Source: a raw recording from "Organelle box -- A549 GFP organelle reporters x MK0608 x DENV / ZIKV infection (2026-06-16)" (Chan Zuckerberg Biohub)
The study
Live human lung adenocarcinoma cells (A549), each well with one GFP organelle marker and one mCherry virus reporter, are filmed with or without dengue or Zika virus, and with the antiviral MK-0608 (blocks viral genome replication) or its solvent DMSO.

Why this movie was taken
It is one of 16 fields of well D1 (dengue virus plus MK-0608, 30 uM); the same marker was filmed in infected DMSO wells and uninfected wells with either treatment. Top left: GFP-SEC61B (endoplasmic reticulum), the archive's maximum projection, which may not span the whole cell depth. Top right: label-free phase, one plane. Bottom left: mCherry pAL40, a dengue infection sensor; from general knowledge, not the record, such sensors are anchored in the endoplasmic reticulum and move into the nucleus once cut by the viral protease. Bottom right: merge, GFP green, mCherry magenta. Spinning-disk confocal, 0.353 µm per pixel. Only 4 frames, at 0, 6, 12 and 18 h after the first; filming began a few hours after virus was added, dose not given. Gamma 0.7, fixed contrast, bright parts can saturate; bleaching, drift and focus are uncorrected. Cells can move, divide or detach unseen between frames.

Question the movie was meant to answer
Where is the sensor signal, and how do the endoplasmic reticulum and the cells look, over 18 h with dengue virus and MK-0608?

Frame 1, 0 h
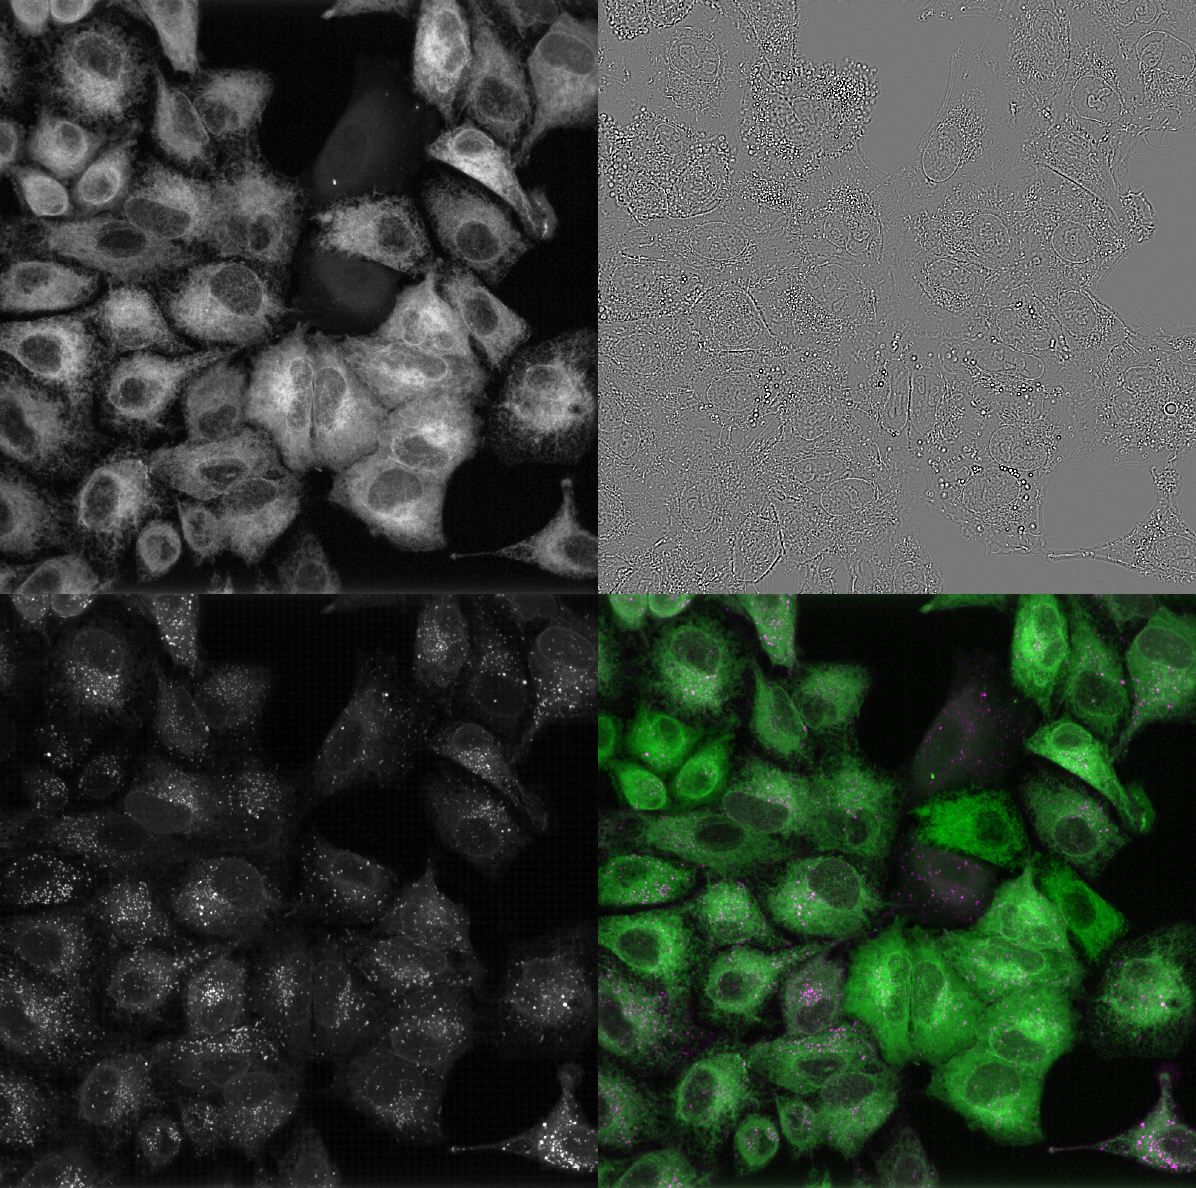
These A549 lung epithelial cells carry the organelle dengue virus depends on. The endoplasmic reticulum (ER) is continuous with the nuclear envelope, and SEC61B belongs to the channel that passes new proteins into it. In dengue infection generally, incoming RNA is translated at this membrane into one polyprotein, the viral NS2B-NS3 protease helps cut it, and replication then remodels the ER into vesicle-filled factories. Sensors of this type sit in the ER until that protease frees mCherry to enter the nucleus. MK-0608, a nucleoside analogue, should stop the polymerase from copying RNA, so too little protease should build up to cut much sensor.

At this start the sensor looks largely uncut: it faintly fills the cytoplasm and rims many nuclei, as expected for ER, and no nucleus stands out as mCherry-filled. Its bright puncta, often clustered beside the nucleus, are probably lysosomes holding acid-resistant mCherry, though sensor aggregates are possible. GFP-SEC61B marks nuclear envelopes and a lacy peripheral network without obvious collapse. Two neighbouring cells almost lack GFP yet carry sensor, so expression varies between cells. Most cells are spread and attached. A few hours after virus addition, this cannot yet separate drug protection from early or absent infection.

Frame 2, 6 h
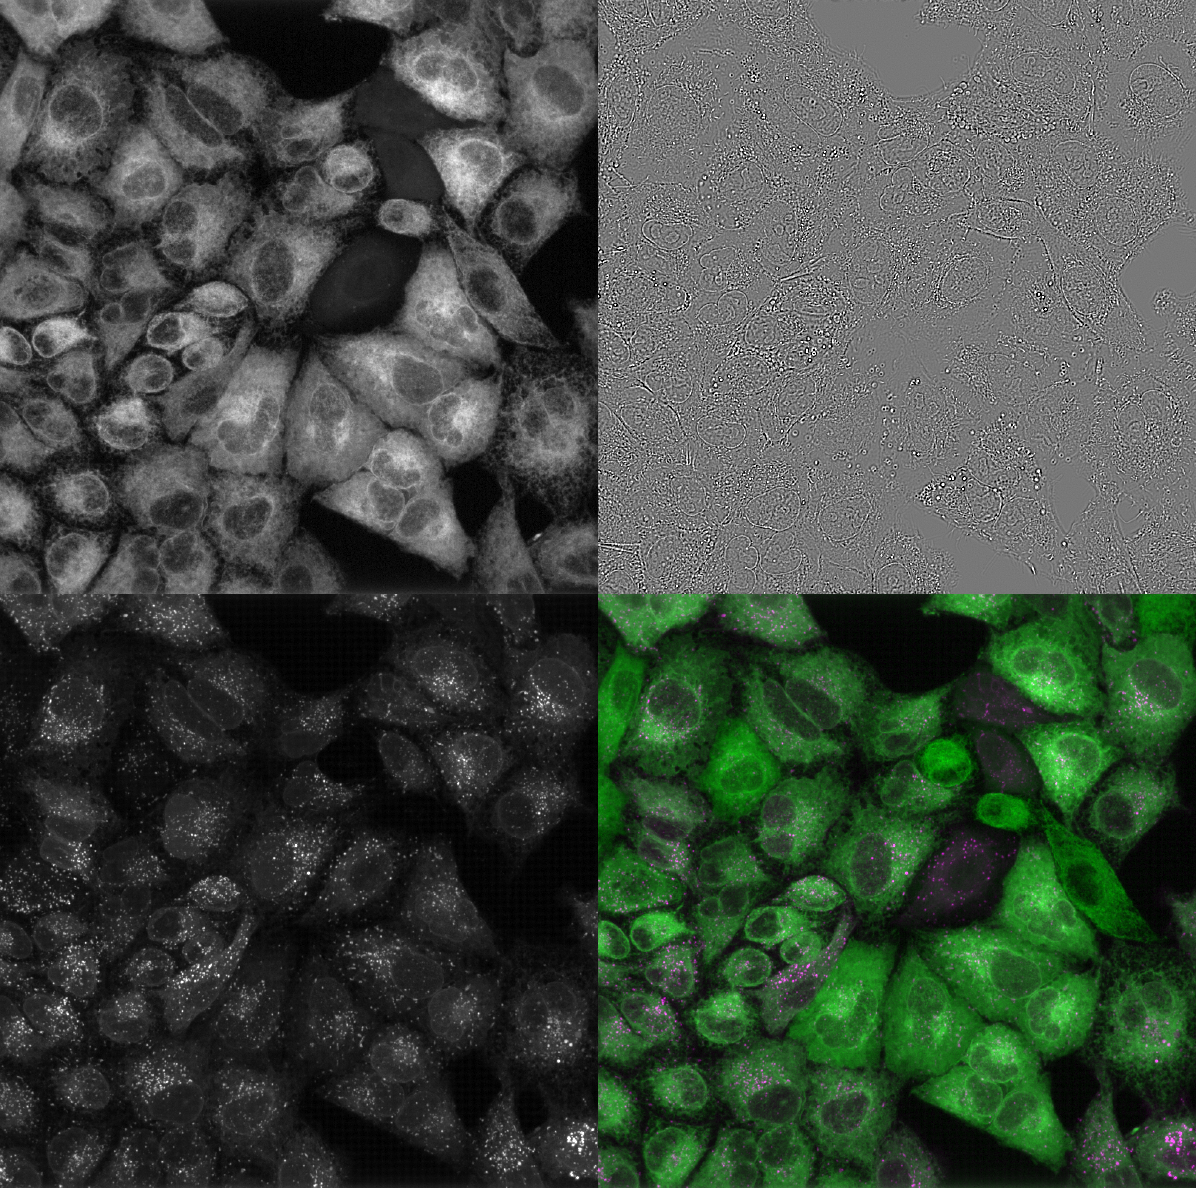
The dengue sensor still reports no clear protease activity. Its mCherry remains in puncta, faint cytoplasmic haze and nuclear rims, and no nucleus has filled. MK-0608 blocking viral RNA copying would produce this, but so would uninfected cells or protease still too scarce, since dengue generally needs many hours to build up its proteins.

The cells themselves keep growing and moving. They fill much of the former open space, and three GFP-poor cells now lie where two did, probably because one divided, although migration is possible. Beside them, two small, compact cells rich in GFP-SEC61B may be daughters of the strongly labelled neighbour. These and a nearby elongated cell carry little sensor, so they would report cleavage poorly.

SEC61B still outlines nuclei and a peripheral ER network, with no widespread collapse. Several nuclei look lobed or paired, but such shapes are common in A549 cells and not evidence of infection.

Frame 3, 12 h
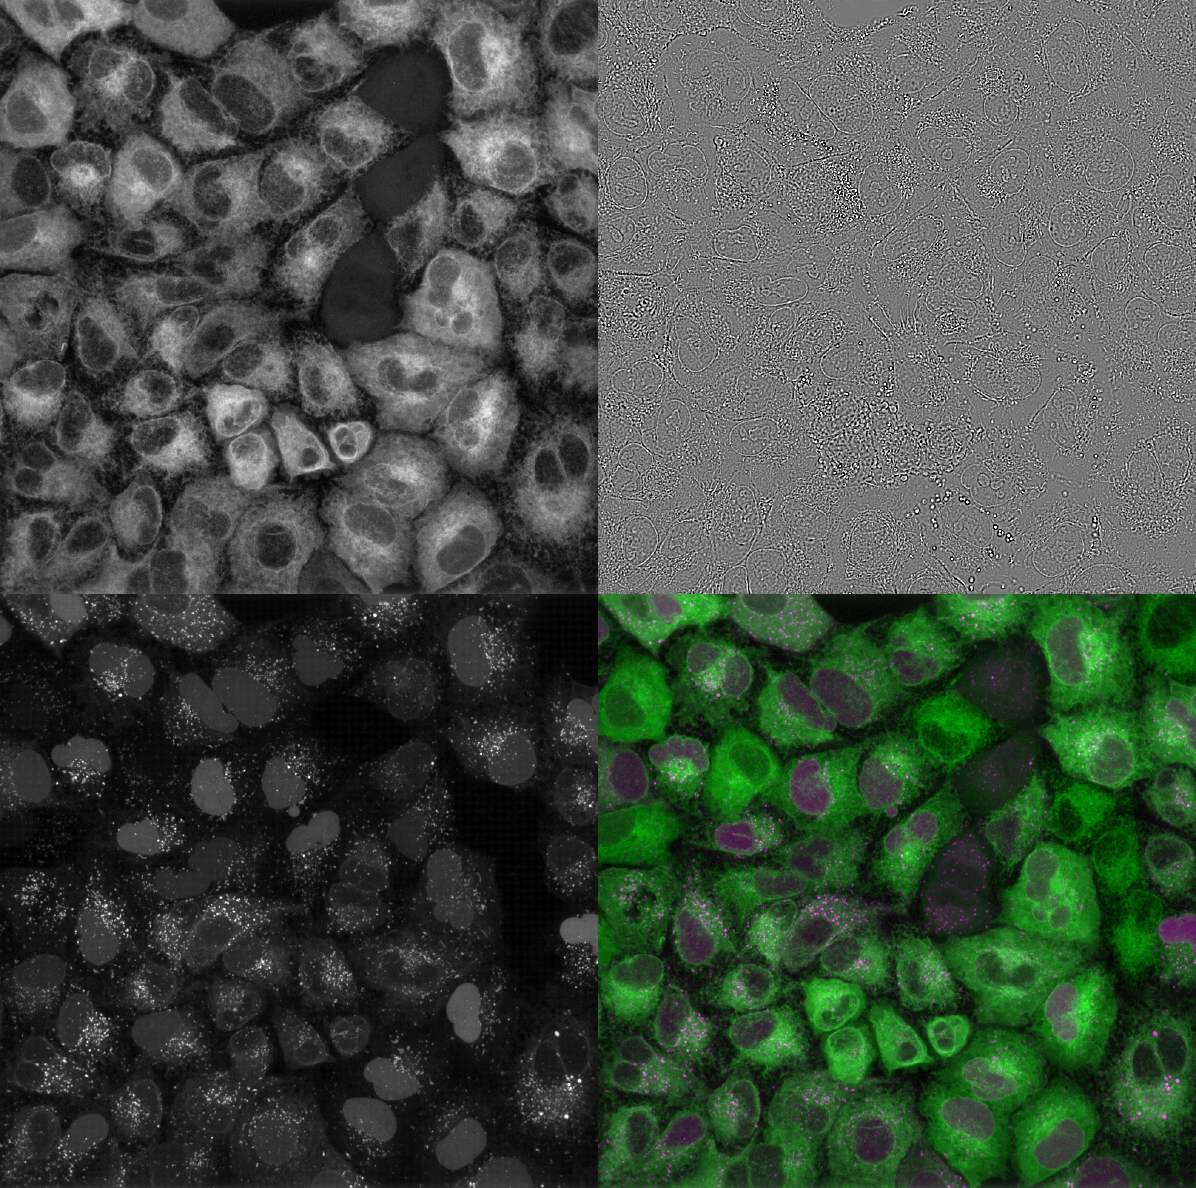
Dengue protease has probably now become active in many of these cells, because the sensor's mCherry has left the ER and filled their nuclei. At 6 h no nucleus was filled; now dozens are, to differing degrees, including lobed and paired ones, so the switch fell within these six hours. In the infected well given only DMSO, some nuclei had already filled by 6 h, and at 12 h a larger share are filled, and more brightly. The blank 6 h picture here was therefore a delay, and MK-0608 probably slows the infection without preventing cutting, although this compares single wells.

Replication may be partly escaping the drug, or protease translated from incoming RNA may be enough, since cut mCherry accumulates in the nucleus. Drug toxicity or cutting by host proteases is an unlikely cause, because uninfected cells given MK-0608 keep the sensor outside their nuclei.

Other nuclei stay dark, including a paired set in a sensor-bearing cell and those of a cluster of compact SEC61B-rich cells that visibly carry sensor, so cells differ in infection or timing. Puncta persist beside filled nuclei, as a lysosomal pool would. The ER keeps its network and nuclear rims, and the cells stay attached and more crowded, without obvious widespread death.

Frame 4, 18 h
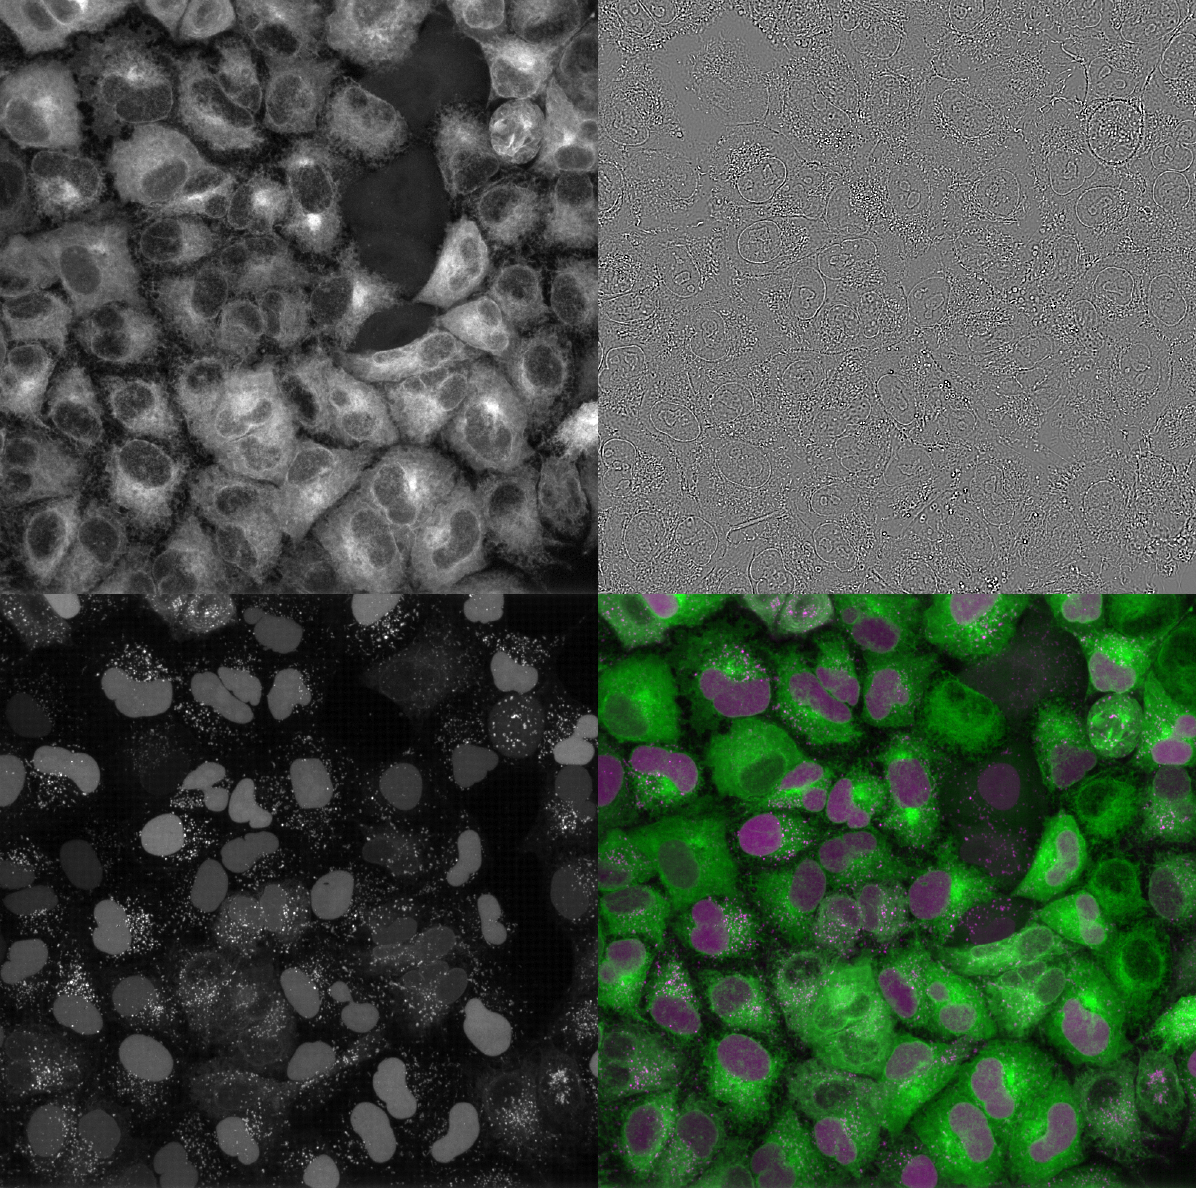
The protease switch has spread and deepened: most sensor-bearing cells now hold mCherry in their nuclei, usually more brightly than at 12 h, with little ER haze left around them. Many of the cells that lagged at 12 h were therefore probably just later. One GFP-poor cell now has a filled nucleus too, so cutting does not depend on strong GFP-SEC61B expression. Low sensor does not hide the switch either, since some sensor-poor cells have faintly but clearly filled nuclei. Roughly ten cells, including a group with lobed nuclei, still keep visible sensor outside dark nuclei, so they are probably uninfected or later still.

In several switched cells SEC61B now concentrates in a compact patch against the nucleus, as when flaviviruses gather ER into perinuclear replication compartments (PMC10754076). Uninfected cells at this time lack such dense patches, and infected DMSO cells have more and brighter ones, so this is probably viral remodelling that MK-0608 has reduced or delayed. It does not prove RNA copying: in a tick-borne flavivirus, nonstructural proteins alone form similar membranes (PMC6714791).

One cell has rounded up, with SEC61B in streaks and no clear nuclear outline, so it is probably dividing, though it could be dying. The rest stay attached, with ER network and nuclear rims largely intact. The compact cluster is no longer recognisable; it may have spread into the lobed group now lying there.

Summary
A549 cells carry an ER-anchored sensor that should release mCherry into the nucleus when dengue protease cuts it. SEC61B marks the ER where dengue generally translates and replicates its genome. At 0 and 6 h the sensor stayed in cytoplasmic haze, nuclear rims and puncta that are probably lysosomal and also occur in uninfected cells, so little had been cut. Between 6 and 12 h mCherry filled dozens of nuclei to different degrees, and by 18 h most sensor-bearing cells had bright nuclei. That delay suits a protease that must first be translated and accumulate; released mCherry collecting in the nucleus then makes the readout cumulative. Roughly ten cells, including a group with lobed nuclei, still held sensor outside dark nuclei at 18 h, while some sensor-poor cells had faintly filled nuclei, so dark nuclei mostly mean little cutting rather than too little sensor. The cells grew crowded and mostly stayed attached. Their ER kept its network and nuclear rims, though SEC61B formed compact perinuclear patches in several switched cells at 18 h.

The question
The movie shows clearly where the sensor is: outside nuclei at 0 and 6 h, in many nuclei at 12 h, and in most sensor-bearing nuclei at 18 h. The ER stays networked throughout, with perinuclear concentration clearest at 18 h, and the cells crowd without obvious mass death, although detached cells could be missed. The other wells help explain this. Uninfected cells, with MK-0608 or DMSO, showed no sensor release like this through 18 h, so it depends on infection and not on the drug. Infected DMSO cells began to switch by 6 h, had about half of measured nuclei filled by 12 h against about a third or fewer with MK-0608, and ended with brighter nuclei and denser SEC61B patches. MK-0608 therefore probably delayed and weakened infection by several hours without preventing protease activity. A second field of the drug-treated well switched more slowly than this one. Each treatment is a single well, virus dose is not given, and translation of incoming RNA might account for some cutting, so continued replication under the drug is likely but unproven.

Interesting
First, some filled nuclei at 18 h are kidney-shaped, with a dense SEC61B patch in the hollow. Lobed nuclei also occur in uninfected cells, but the dense patches do not, and infected DMSO cells have many. Flaviviruses do gather ER into perinuclear replication compartments (PMC10754076), so the patch is probably viral (moderate confidence); whether it indents the nucleus is open. Staining for double-stranded RNA and NS3 would test this.

Second, one cell near the field's edge at 18 h has bright mCherry clumped at its centre without a filled nucleus. The clumps are probably gathered puncta, as rounded uninfected cells also show, so its sensor need not have been released. My confidence is moderate; a lysosome dye and z-stacks would decide.

Third, refractile granules are conspicuous over the compact, SEC61B-rich cells at 0 h and again over the compact cluster at 12 h, then sparse at 18 h when no such cluster is recognisable. Granule-rich compact cells also occur in uninfected wells. The change therefore probably follows cell spreading and focus, and gives no evidence that dengue consumed lipid droplets, though a neutral-lipid dye would be needed to exclude it.

